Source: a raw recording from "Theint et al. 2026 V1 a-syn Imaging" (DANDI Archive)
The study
Lewy body dementias involve alpha-synuclein aggregates in cortical neurons and impaired visual perception. The authors injected primary visual cortex (V1) of Thy1-jRGECO1a mice with alpha-synuclein pre-formed fibrils, which seed aggregates, or a control solution, then imaged the mice awake through a cranial window over the following months.

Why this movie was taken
It is one of many recordings made to measure spontaneous and visually evoked activity. Here the head-fixed mouse faces a black screen, 3 months after injection; no stimulus is given. The file does not say which injection it got. Upper layers of V1 are imaged. jRGECO1a is a red calcium indicator that brightens in neurons and their processes when they fire; it does not report aggregates. Left: fluorescence, fixed contrast. Right: dF/F in the same field against each pixel's 30th percentile in this clip, black 0% to white +92%; faint flickering grain is photon noise. Pixels 1.1 µm, each panel about 410 µm wide. The clip is 59.6 s (150 frames, 0.4 s apart, each averaging 4 raw frames at 10 Hz), an excerpt of a 3000-frame recording. Frames were rigidly aligned; motion in depth remains and bleaching is uncorrected. Averaging and smoothing hide fast or fine events. The view may be rotated or mirrored.

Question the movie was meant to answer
Which cells in this field change in fluorescence without visual stimulation, when, how often and how strongly?

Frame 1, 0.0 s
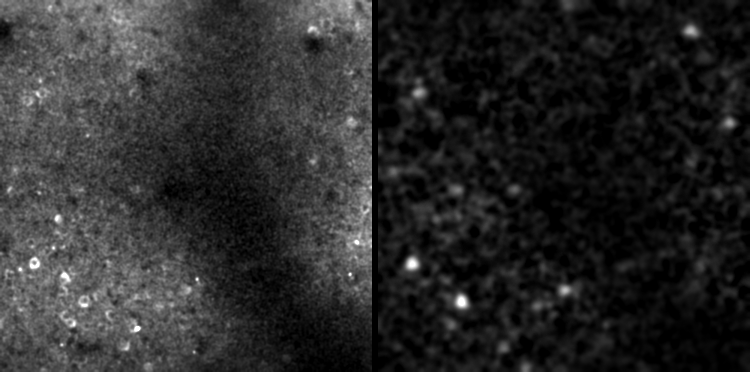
The system is a network of neurons in the upper layers of V1 in an awake mouse. Thy1-driven jRGECO1a is expressed mainly in excitatory pyramidal cells. When one fires, calcium enters through voltage-gated channels and the indicator brightens. As calcium is pumped out the signal falls fast, with a half-time of about 0.11 to 0.18 s in V1 of anesthetised Thy1-jRGECO1a mice (PMC6181368), so each event summarises a spike or burst and a brief one can vanish between frames. With only a black screen, firing must come largely from recurrent cortical input, ongoing thalamic drive and arousal or movement signals. The clip tests how often and how strongly each cell does this; alpha-synuclein seeding could alter it, but this mouse's injection is unknown.

Several somata appear as rings because the indicator is largely excluded from the nucleus. The broad dark band is probably the shadow of an overlying vessel, so silence there may mean poor detection.

Activity is already sparse and uneven. Two ring-shaped neurons in the brightest cluster are well above their own baselines, and weaker signals mark a cell beside the vessel shadow, one next to a small dark hole, probably a vessel in cross-section, and a few others. Neighbouring bright somata show almost no dF/F, so resting brightness, set partly by indicator level, does not equal firing. The two strong transients may have begun before the clip.

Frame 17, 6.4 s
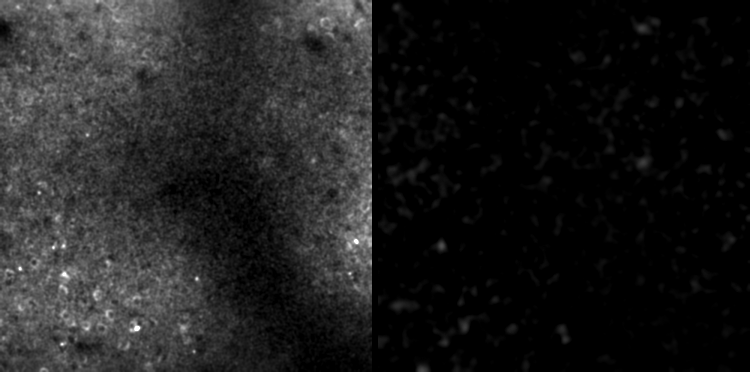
The cortex passes from a burst of activity through a lull of about 3 s into a second co-activation that peaks at 4.8 s, then quietens. One of the two opening neurons is near baseline by 0.8 s; the other is still at the top of the dF/F scale at 0.4 s and near baseline by 1.2 s. Spiking that stops at different moments, followed by fast calcium clearance, explains both.

At 4.8 s a neuron at the lateral edge across the vessel shadow reaches the top of the scale, and a thin process beneath it, probably a dendrite, lights up with it. A distant neuron that was weakly active at the start is equally strong, another near it rises to about 74%, and one of the opening cluster neurons returns. All weaken by 5.2 s, when a previously quiet neuron in the cluster takes over at the top of the scale. By 6.4 s these signals are gone. Diffuse dF/F between somata averages about 9% at 4.8 s against 1 to 2% in the lull, so dendrites and axons are probably sharing a common input, recurrent or arousal-linked.

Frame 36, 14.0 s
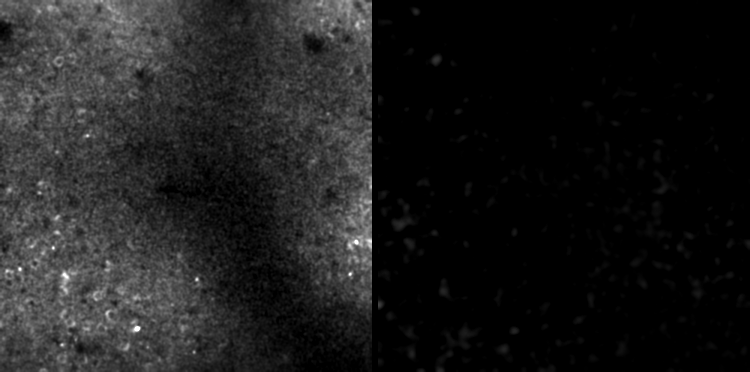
V1 activity builds slowly, then breaks up into brief turns by single neurons. A soma beside the vessel shadow opens the interval at 6.8 s, at about 70%, and fades within 1 s. The diffuse dF/F climbs from about 3% at 8.0 s to nearly 6% at 10.0 s, collapses below 1% by 11.6 s, returns for a moment at 12.4 s and is gone by 14.0 s. This probably reflects shared synaptic drive to dendrites and axons, perhaps tied to arousal, which the recording does not report.

Individual somata follow that background only loosely. Two neighbours near the field edge brighten weakly at 7.6 s. A nearby ring-shaped neuron reaches the top of the scale at 10.4 s and is near baseline by 11.2 s, as expected after a spike burst. The lateral-edge neuron across the vessel shadow is as strong at 12.4 s, again with its thin process, and fades over 0.8 s. One cluster neuron that took part in both earlier episodes pulses at 10.8, 11.6 and 12.4 s with dips between, so it is probably firing separate bursts. Its 11.6 s pulse comes when the diffuse signal is minimal, so somatic firing need not accompany a field-wide rise. By 14.0 s almost nothing remains.

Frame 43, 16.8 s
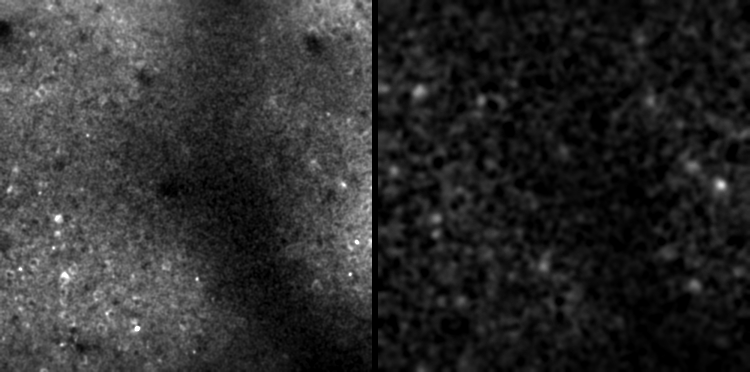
Individual V1 neurons fire one after another over this interval, not as one synchronous burst. A ring-shaped soma near the lower field edge rises sharply at 14.4 s and fades in steps through 14.8 to 15.2 s; because the indicator clears faster than that, some spiking probably continued. A cell at the lateral edge of the bright cluster follows at 14.8 s. By 16.0 s a different neuron further along that edge is strongly active, with a weaker partner; both decline at 16.4 s. Across the vessel shadow, three small sources roughly 10 µm apart brighten in turn at 16.0, 16.4 and 16.8 s, the last reaching 78%. They are probably neighbouring cells or processes rather than one cell that builds up.

At 16.8 s the diffuse dF/F jumps from under 3% to over 7%, and a soma in the upper field and a compact one above the cluster rise with it. A field-wide step within 0.4 s is within the speed of the indicator, so shared input to dendrites and axons remains the likelier cause. Several cluster rings are faint at this moment, but dark unlabelled profiles and fine bright puncta keep their contrast, which argues for low calcium in those cells rather than a shift in depth.

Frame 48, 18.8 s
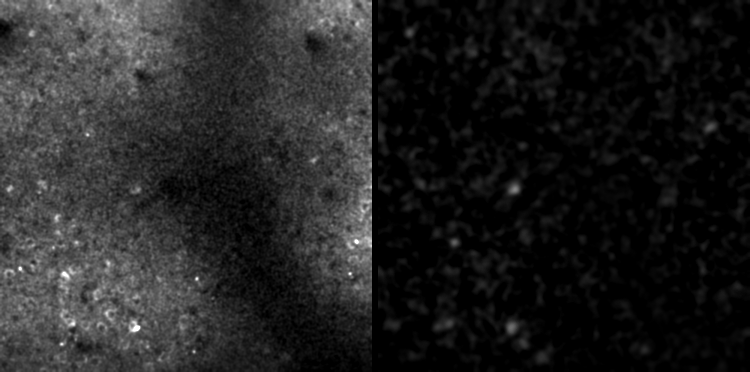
V1 neurons pass through a dense bout of firing lasting about a second, then quieten. The diffuse dF/F peaks at about 11% at 17.2 s, and several separate somata rise with it: one near the upper field corner, one beside a small vessel profile, one at the margin of the vessel shadow and others across it. The strongest event is in a ring-shaped neuron at the lateral field edge, which begins weakly at 17.2 s, is intense at 17.6 to 18.0 s, fades at 18.4 s and is near baseline by 18.8 s. That fits a spike burst followed by calcium clearance. Another soma rises at 18.0 s, and one by the central vessel at 18.8 s, so recruitment is staggered.

In the bright cluster a column of rings becomes clear by 17.6 s, and one of them climbs to about 80% and then falls in steps over the next 0.8 s. Firing explains this better than refocusing, since fine puncta nearby do not sharpen. The diffuse signal drops by 18.0 s while the edge neuron is still strongly active, again separating somatic firing from the field-wide change.

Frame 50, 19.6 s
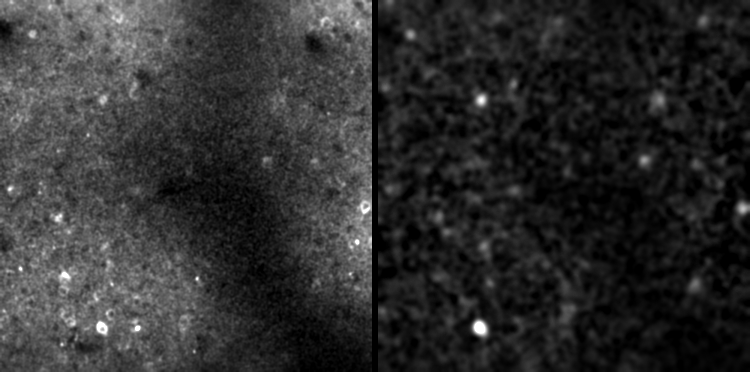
V1 somata fall nearly silent, then several widely separated neurons brighten together within one 0.4 s step. The soma by the central vessel that was active at 18.8 s, and a weaker one in the bright cluster, are near baseline by 19.2 s, although the diffuse dF/F has already begun to climb, from about 2% at 18.8 s to 5% at 19.2 s and 9% at 19.6 s. Input to dendrites and axons may therefore be rising before the somata respond.

At 19.6 s a ring-shaped neuron in the cluster jumps to the top of the dF/F scale, joined by a soma in the upper field at nearly 90%, one at the lateral edge and weaker ones across the vessel shadow. Shared recurrent or arousal-linked input could recruit them together, with the strongest cell firing a burst. A depth shift bringing cells into focus is the alternative, but dark unlabelled profiles and fine puncta keep the same contrast across the step, so real co-activation is better supported. The strongest cell reaches the ceiling of the scale, so its true amplitude is unknown.

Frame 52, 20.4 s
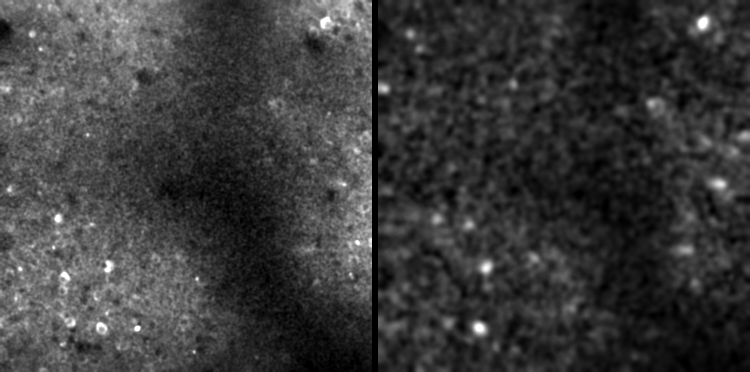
Firing spreads to a new set of V1 neurons as the field-wide signal keeps climbing. The diffuse dF/F reaches about 12% at 20.0 s and 15% at 20.4 s. The ring-shaped cluster neuron loses only a little fluorescence and stays at the top of the dF/F scale, so it must keep spiking, since the indicator would otherwise have cleared. The upper-field soma that brightened with it falls from nearly 90% to about 40% at 20.0 s and 36% at 20.4 s, and the lateral-edge one also drops but stays above baseline. These remnants fit fast calcium clearance after brief bursts and make the 19.6 s co-activation more convincing.

The neuron near the vessel profile in the upper corner climbs from faint to intense over three successive frames, probably through repeated spiking. A cell across the vessel shadow peaks at 20.0 s and then weakens to a ring. Another nearby flares to the top of the scale at 20.0 s with faint signal around it, possibly its dendrites, and looks elongated at 20.4 s. A compact cluster soma joins abruptly at 20.4 s at nearly 90%. Fine puncta are not stretched in that frame, so a general movement does not explain these late rises.

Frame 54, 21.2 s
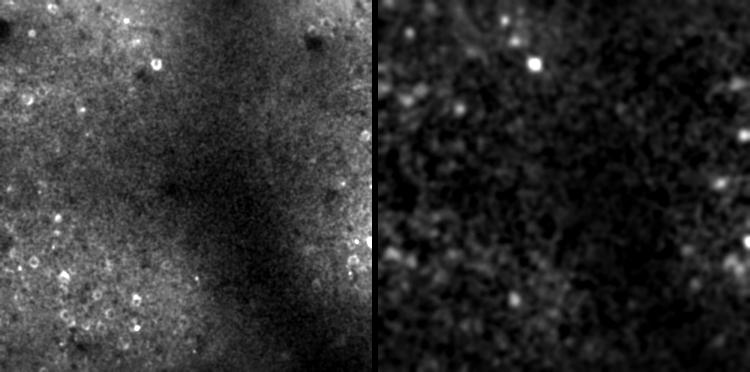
V1 reaches the peak of its shared activity and then begins to fall. At 20.8 s the diffuse dF/F averages about 18%, highest in the bright cluster and across the vessel shadow, and roughly twenty separate somata or processes stand out above it. In the cluster, neighbours of the earlier strong neuron light up in a row, with others nearby at 80 to 90%. By 21.2 s the diffuse signal has halved and most of the row is at 20 to 30%. This is what a brief common drive, recurrent or arousal-linked, would produce once it ends, because jRGECO1a can lose most of its signal within 0.4 s.

The same clearance explains the upper-corner neuron, which drops through 56% to a faint signal, and the strong cluster neuron, which falls from about 70% to 22%. Across the vessel shadow, one cell stays active throughout and another at the lateral edge holds its rise over two frames, so these two keep firing. At 21.2 s the activity moves toward the upper field, where a ring-shaped neuron beside the small vessel profile jumps to the top of the scale with weaker partners. A small displacement of the tissue cannot be excluded at that moment, but fine puncta keep their contrast.

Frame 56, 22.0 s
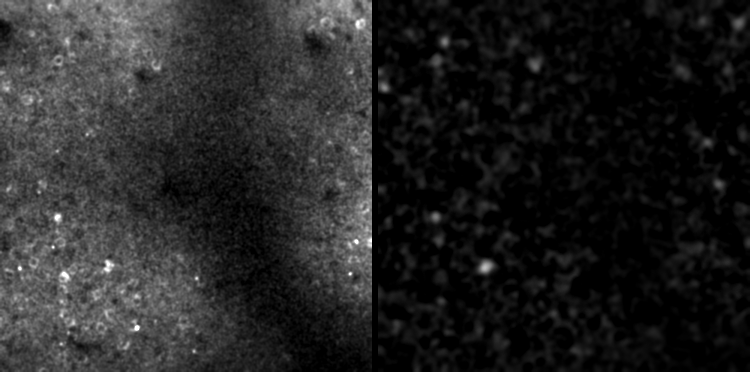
V1 activity winds down from its field-wide peak, with a few neurons overlapping in turn. The ring-shaped neuron beside the small vessel profile is still near the top of the scale at 21.6 s and down to about 35% by 22.0 s, as expected when a burst ends and calcium is cleared. A ring-shaped soma toward the near lateral edge, at about half the scale at 21.2 s, peaks near 90% at 21.6 s and is almost gone by 22.0 s, consistent with a brief burst. Across the vessel shadow, the lateral-edge signals weaken over the same steps.

At 22.0 s the diffuse dF/F drops from 8% to 3% and several cluster rings dim together. Fine puncta and dark unlabelled profiles keep their contrast, so this quiet is more likely the end of a shared drive than lost detection. The one clear signal left in the cluster, a compact soma at about 65%, is the neuron that joined at 20.4 s. It had dimmed by 21.2 s, so it is probably firing a second burst.

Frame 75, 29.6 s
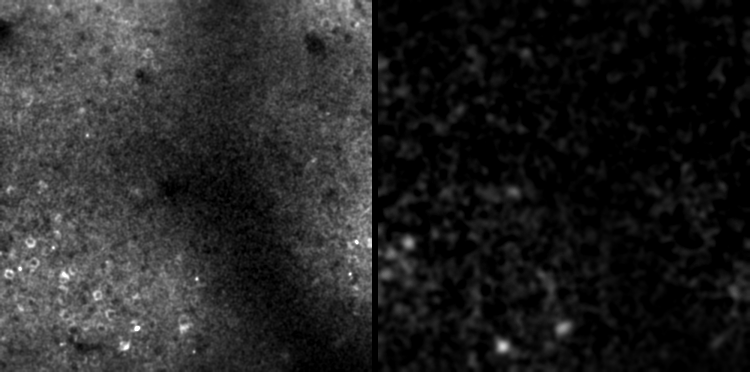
V1 firing stays sparse, but a few neurons burst repeatedly and form a small co-activation at 26.0 to 26.8 s. At 23.2 s the field is almost silent apart from a ring-shaped soma low in the bright cluster and a weak one across the vessel shadow. The cluster cell reaches the top of the scale at 24.0 s, declines to about 25% by 25.2 s, and returns to the top from 26.0 to 26.8 s. Two separate bursts, the second sustained, explain this.

At 24.4 s a lateral-edge neuron across the shadow and one above the cluster join in. The edge neuron also bursts again, peaking with the cluster cell at 26.4 s while diffuse dF/F is only about 1.5%, so strong local firing needs no field-wide rise. At 26.8 s a ring-shaped neuron at the cluster's lower shadow side and another below it rise too, now with diffuse dF/F above 5%. Their signals at 27.2 s, in an otherwise silent field, are the decaying tails of those events.

By 29.6 s a compact body directly against that ring, not the ring itself, is active, alongside a strong neighbour and weaker cells at the cluster's lateral margin.

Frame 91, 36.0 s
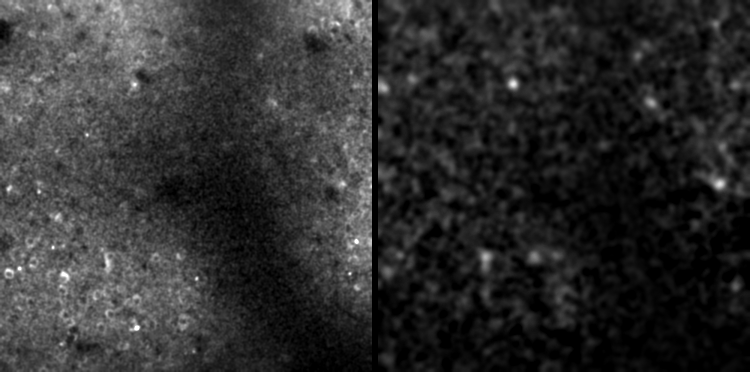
V1 produces two short co-activations separated by a near-silent moment at 32.8 s, then activity moves to other cells. The ring-shaped neuron at the cluster's lower shadow side reaches the top of the scale at 32.0 to 32.4 s, together with a soma near the central vessel that had built up since 31.2 s. Both are weak or gone at 32.8 s.

The ring neuron then bursts again at 34.0 s, joined by three well-separated cells: a soma near the central vessel, one near the opposite lateral edge, both at the top of the scale, and a neuron by the upper-corner vessel that peaks one step later at 34.4 s. The declines run over one to three frames, with the soma near the central vessel slowest, so these are bursts followed by calcium clearance. Diffuse dF/F stays near 4%, so a few neurons can fire together strongly without a large field-wide rise. Shared recurrent or arousal-linked input could explain it.

By 36.0 s the diffuse dF/F has doubled, a soma beside the upper small vessel and one beside the lateral vessel are active, and another across the shadow, seen at 31.6 s, strengthens again. An elongated signal in the cluster may be a dendrite or adjoining somata.

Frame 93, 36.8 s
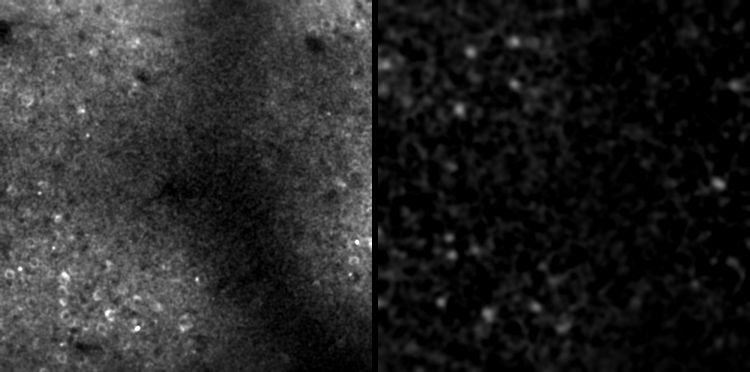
The V1 neurons active at 36.0 s wind down at different rates, while a scattered set of weaker signals replaces them. The soma beside the lateral vessel stays strong at 36.4 s and is dimmer but still clear at 36.8 s. The soma by the small upper vessel weakens across the same steps. Since the indicator clears within a frame or two, both declines imply that spiking tapers off rather than stopping at once. The cell across the shadow becomes weaker and is then lost, and the elongated cluster signal drops out by 36.4 s. A lateral-edge soma brightens only at 36.4 s, perhaps a brief weak burst.

At 36.8 s several upper-field and cluster somata show modest dF/F together, at 40 to 50%. Two of the upper-field cells had already begun to rise at 36.4 s. Diffuse dF/F halves at the same moment, which makes these somata easier to pick out. Fine puncta and dark unlabelled profiles keep their contrast, so weak firing explains this loose co-activation better than a change of focus. These cells may be responding to the shared drive of the preceding second just as it ends.

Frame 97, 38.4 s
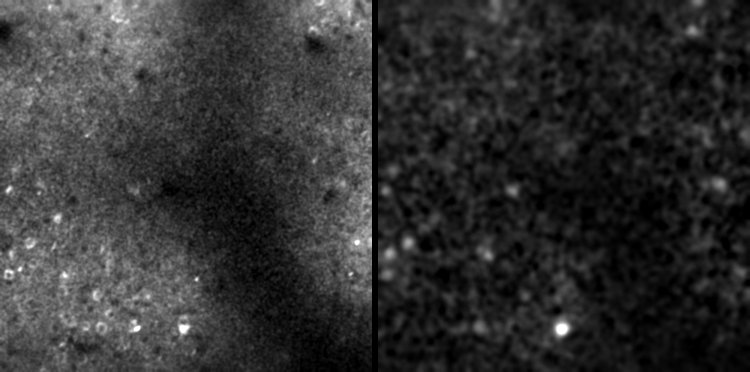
Two V1 neurons fire strongly in succession, first against a quiet network and then as field-wide activity returns. A soma beside the central vessel rises at 37.2 s, peaks at 37.6 s while diffuse dF/F is only about 2%, and fades through 38.0 to 38.4 s. This graded decline fits a burst with some continued spiking. As it fades, a compact neuron at the lower shadow side of the bright cluster becomes intense within one 0.4 s step and stays so at 38.4 s. It lies directly against the ring-shaped neuron that burst at 34.0 s, and that ring stays much weaker, so the two touching cells fire independently. Its other bright neighbours change little, which favours a burst.

At the cluster's lateral margin, one soma is active only at 37.2 s; a different one nearby rises at 38.0 s and persists. Most of the modest signals seen at 36.8 s are gone by 37.6 s, consistent with weak firing.

By 38.4 s diffuse dF/F has jumped from under 4% to about 10%, probably a shared input. Fine puncta lose about a fifth of their contrast then, so the tissue may also have moved slightly, and new weak signals along that margin are less certain.

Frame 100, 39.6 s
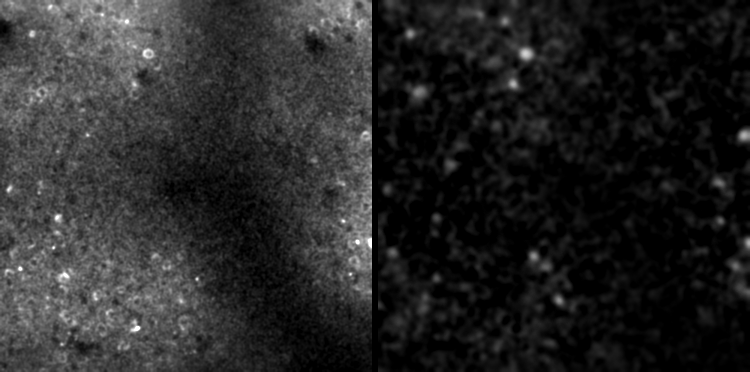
V1 reaches another field-wide peak, with diffuse dF/F at about 11% at 38.8 s, and firing shifts from the lower cluster to neurons in the upper field and across the vessel shadow. About fifteen separate sources stand out at 38.8 to 39.2 s before the diffuse signal falls back to under 5% by 39.6 s. A ring-shaped soma in the upper field jumps to the top of the dF/F scale at 39.2 s and is weaker by 39.6 s. The soma beside the small vessel profile rises at 38.8 s, peaks at 39.2 s and dims. Both fit bursts followed by calcium clearance. One neuron of a pair above the cluster's shadow-side edge brightens first, its partner joins, and both fade. Across the shadow, a lateral-edge ring stays raised from 38.8 s.

The intense compact cluster neuron falls from the top of the scale to about 40% between 38.4 and 38.8 s and to 16% by 39.2 s, which is well within the clearance speed of jRGECO1a, so a burst remains the best reading. Fine puncta are dimmest at 38.8 s, so a small displacement may contribute to the weaker signals. A well-resolved ring above the small vessel becomes bright at 39.6 s, after they recover only partly, so firing or refocusing are both possible for it.

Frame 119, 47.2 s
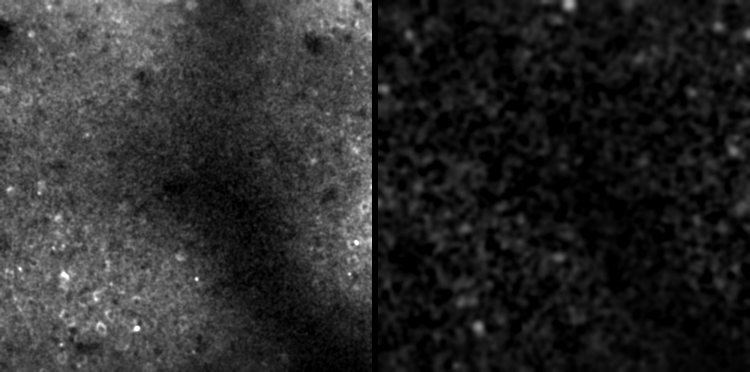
V1 neurons keep firing in turns, but at 44.0 to 44.8 s several fire together. A ring-shaped neuron at the lateral edge of the lower field stays at the top of the scale from 44.0 to 45.2 s and falls to about 30% at 45.6 s, so it must spike throughout. At 44.4 s it is joined by the ring at the cluster's lower shadow side, which has been active on and off since 40.0 s, a neuron across the vessel shadow, and one higher on the shadow margin. This group is widely spread, so shared recurrent or arousal-linked input is likely. The shadow-margin neuron dims and then bursts more strongly at 46.4 s, amid other separate cells and diffuse dF/F near 9%.

In the upper field, the ring above the small vessel falls in steps from 40.8 to 42.4 s, returns at 44.8 s and again at 46.0 s, and fades by 46.8 s. Such graded declines favour repeated firing over loss of focus. The soma beside that vessel stays raised into 44.8 s. A compact neighbour is intense at 42.0 s and again at 44.4 s.

By 47.2 s most somata are weak, while diffuse dF/F is still about 6%, so the network is less active rather than silent.

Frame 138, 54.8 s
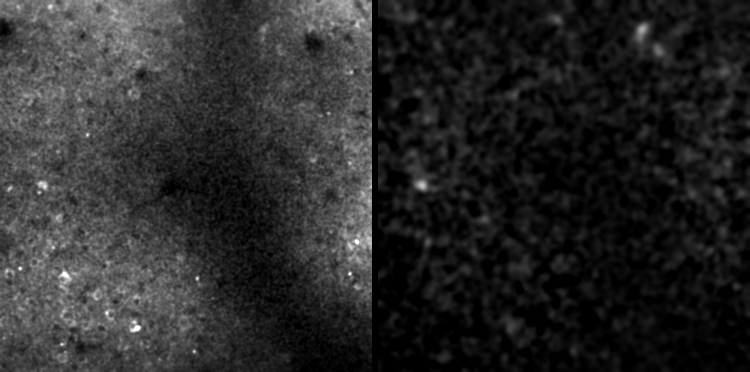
V1 stays sparse, with some neurons firing again and others taking brief turns. The ring-shaped soma at the cluster's shadow-side margin, active at 44.4 and 46.4 s, rises modestly at 48.4 s, is lost at 49.6 to 51.2 s, reaches about 83% at 52.4 s and fades in steps to baseline by 53.6 s. Repeated bursts explain this. A faint tail beside it at 52.4 s could be a dendrite.

Two stronger events frame that one. A cell near the lower field edge reaches the top of the scale at 50.4 s for a single frame, while diffuse dF/F is only about 2%, so it fires a brief burst without a field-wide rise. The ring at the lateral edge of the lower field, so active at 44.0 to 45.2 s, returns to about 90% at 53.2 s and is near baseline by 54.0 s.

Upper-field cells fire at 48.0 to 48.4 s. At 49.6 s the network is almost silent, with diffuse dF/F below 1% although cluster somata remain visible, so the quiet is real. Across the shadow, one lateral-edge neuron is active at 50.8 to 51.2 s and another at 52.4 s. By 54.8 s a soma above the cluster brightens, probably through firing. A smeared pair toward the corner vessel may be neurons or dendrites.

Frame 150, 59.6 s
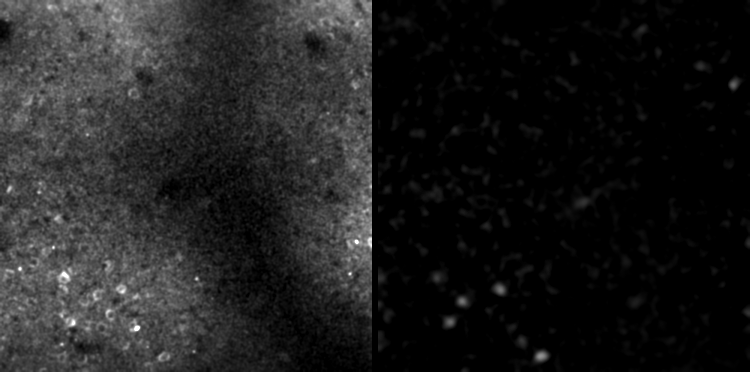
V1 produces two more clusters of activity separated by near silence at 56.8 to 57.2 s. At 55.6 s, a ring-shaped soma near the shadow margin, another in the middle field, one at the lower edge of the cluster and weaker upper-field cells brighten together as diffuse dF/F reaches about 9%. The first two fade in steps, the shadow-margin cell remaining faint at 57.2 s, so their spiking tapers off. The lower cell drops from about 78% to 29% and then to baseline by 56.4 s, as calcium clearance allows once a burst stops.

A soma below the corner vessel is intense at 58.0 s, dims, and rises again at 59.2 s. In the cluster, one neuron rises at 58.0 s, is strong at 58.8 s and reaches the top of the scale at 59.2 s. It is one of the two neurons active when the clip began. Two others bright at 58.8 s fade to about 20% by 59.2 s, consistent with brief bursts. Some of the cluster signals at 59.6 s are tails from 59.2 s, when diffuse dF/F was still about 6%; two other weak ones are new. A slight tissue displacement near 58.4 to 58.8 s cannot be excluded. The clip ends with sparse, uneven activity, but cannot show whether alpha-synuclein altered it.

